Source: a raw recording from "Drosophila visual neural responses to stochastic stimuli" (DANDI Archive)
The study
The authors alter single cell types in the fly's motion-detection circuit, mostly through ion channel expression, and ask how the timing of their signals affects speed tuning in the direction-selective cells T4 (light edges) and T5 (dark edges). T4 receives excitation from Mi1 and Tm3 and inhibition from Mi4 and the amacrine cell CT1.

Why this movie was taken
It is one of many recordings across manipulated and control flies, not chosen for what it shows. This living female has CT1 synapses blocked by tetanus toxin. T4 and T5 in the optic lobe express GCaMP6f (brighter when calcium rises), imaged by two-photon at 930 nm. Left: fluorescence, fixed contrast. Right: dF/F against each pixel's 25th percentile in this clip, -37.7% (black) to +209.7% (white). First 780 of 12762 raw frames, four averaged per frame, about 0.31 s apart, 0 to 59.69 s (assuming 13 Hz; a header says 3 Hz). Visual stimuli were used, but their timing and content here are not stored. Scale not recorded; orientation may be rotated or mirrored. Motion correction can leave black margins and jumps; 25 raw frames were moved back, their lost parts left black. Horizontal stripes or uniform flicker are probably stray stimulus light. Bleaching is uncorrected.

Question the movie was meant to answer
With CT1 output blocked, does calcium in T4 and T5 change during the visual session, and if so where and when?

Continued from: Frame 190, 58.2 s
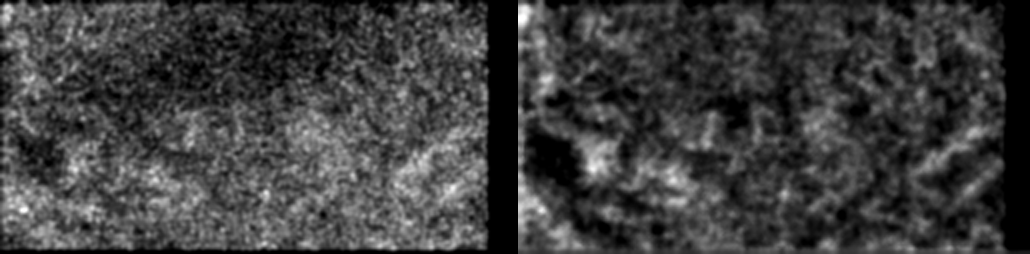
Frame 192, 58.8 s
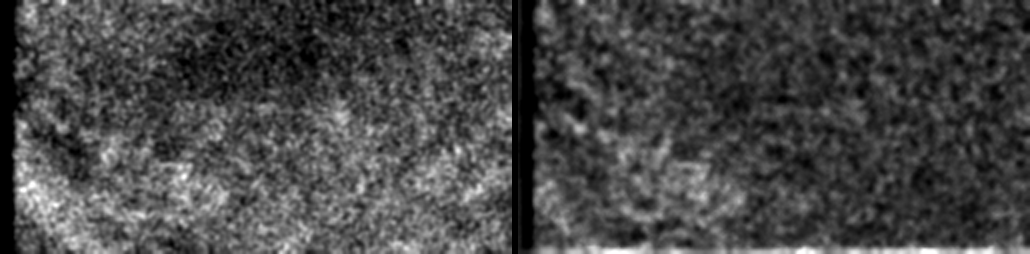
A group of T4/T5 processes beside the dark gap carries a real calcium rise, now separated from the movement. At 58.5 s the tissue is still displaced, and the lumps there have joined into a brighter, branching patch. By 58.8 s the tissue is back near its usual position: the gap is no longer far below baseline, the central patch is again distinct, and the parallel processes near the opposite margin lose their dF/F while remaining faintly visible in raw fluorescence.

Once the movement is allowed for, the branching patch is about 40% above the quiet neuropil both before and after this return, so calcium has risen and then held; its apparent weakening in dF/F is only realignment. A small remaining focus error is possible.

The patch lies where the lumps lit at 9.5 to 9.8 s, with a similar pattern, and the stimulus light is again rising. The same few columns are therefore probably answering the same change in the scene. CT1's contribution remains unreadable. The bright strip at one edge is a margin effect.

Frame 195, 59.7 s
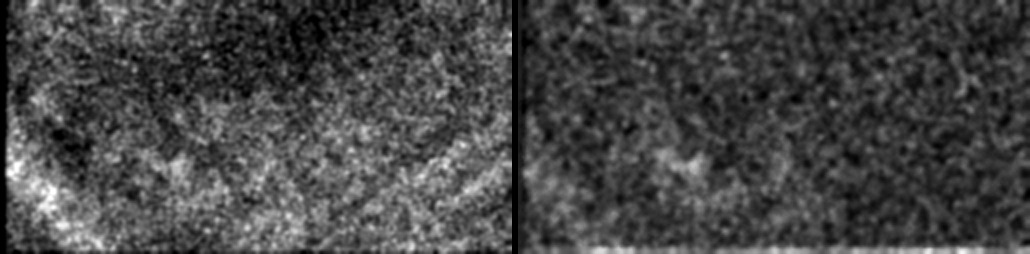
Calcium in the active T4/T5 group becomes confined to a smaller core while its surroundings fade, so this activity outlasts the tissue movement. The branching patch blurs into a broad haze at 59.1 s and then declines as a whole, from about 40% to 25% above the quiet neuropil by 59.7 s. At 59.4 s a compact core within it brightens in both raw fluorescence and dF/F, and it is still raised, slightly weaker, at 59.7 s. The parallel streaks near the opposite margin have their usual place and contrast, so refocusing explains the core poorly. Renewed or continuing input to one or a few columns is more likely.

The marginal band also brightens, beginning at the end that led near 10 and 34 s, which makes a further stimulus-driven rise likely.

The clip ends before the core recovers. Over this minute, T4/T5 neuropil with CT1 output blocked shows sparse, local calcium rises when the stimulus light changes and long quiet periods when it is steady. The scene itself is unknown, and none of this can be attributed to losing CT1 without matched controls.

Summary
T4 and T5 compute the direction of light and dark edges from excitation and inhibition arriving from neighbouring points of the eye. CT1 normally supplies local inhibition to their dendrites; here tetanus toxin should block it.

The T4/T5 neuropil is quiet for most of this minute, with short local episodes. The clip also carries a stimulus trace: a field-wide background, nearly equal in dark and bright tissue, rises at about 8 to 12 s, falls at 24.5 to 27 s, rises at 33 to 35 s, falls at 48 to 51.5 s and rises from 57.5 s. It is probably stray display light, repeating about every 24.5 s, and other flies of the dataset, including an unmanipulated CT1-driver control, show a similar cycle. Apart from a marginal cluster already active at the start, each clear episode falls in or beside these changes: band, lumps and branching processes at 9.2 to 12.6 s, a marginal spot at 24.3 to 27 s, the strongest sequence at 33.8 to 37 s, a patch and long thin process at 47.4 to 48.3 s, and lumps beside the dark gap from 57.8 s. Steady light, bright or dim, leaves the neuropil quiet.

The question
Yes, locally and intermittently. Calcium in T4/T5 changes with CT1 output blocked, mainly when the stimulus light changes. The best evidence is the slow fall of the first cluster (0.9 to 5 s), the wave along the band and the branching processes (9.2 to 12.6 s), the ordered sequence from 34.2 to 36.9 s, and the patch that remains after movement is allowed for (58.5 to 59.7 s). The spot at 24.9 s lies at the tissue edge and is less secure, and the abrupt change at 57.5 s is displacement. Quiet neuropil under steady light, as at 46.2 s, argues against continual large bursts. The control fly also has local episodes around the light changes, but imaging planes and brightness differ, so any effect of losing CT1 on size, direction or speed tuning cannot be judged. T4 for rises and T5 for falls is likely but not shown.

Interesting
1. The first cluster takes seconds to fade, whereas activity near 12 s disappears within a few tenths of a second. Input or calcium clearance may differ between processes. Confidence is low to moderate, since the onset is unseen and focus may drift. Repeated identical stimuli with a second, calcium-insensitive marker, in control and CT1-blocked flies, would test this.

2. The same structures return on successive light rises: the strand near one margin at 12.0 and 34.5 s (pattern correlation 0.78), the lumps at 9.8 and 58.8 s (0.58), and the marginal band, which starts each time at the same end. They are probably columns driven by the same part of the stimulus. Confidence is moderate; strength and order differ between repeats, perhaps because edge direction does. The stimulus log and receptive-field mapping would test it.

3. The large displacement at 57.5 to 58.5 s begins as the light rises, so the fly may have moved in response to it. Movement could change visual gain: in other flies, octopamine, released during flight, alters motion-sensitive neurons [PMC3411070]. Confidence in a link is low, because most other episodes came without large displacement. Filming behaviour with a reference marker would separate these.

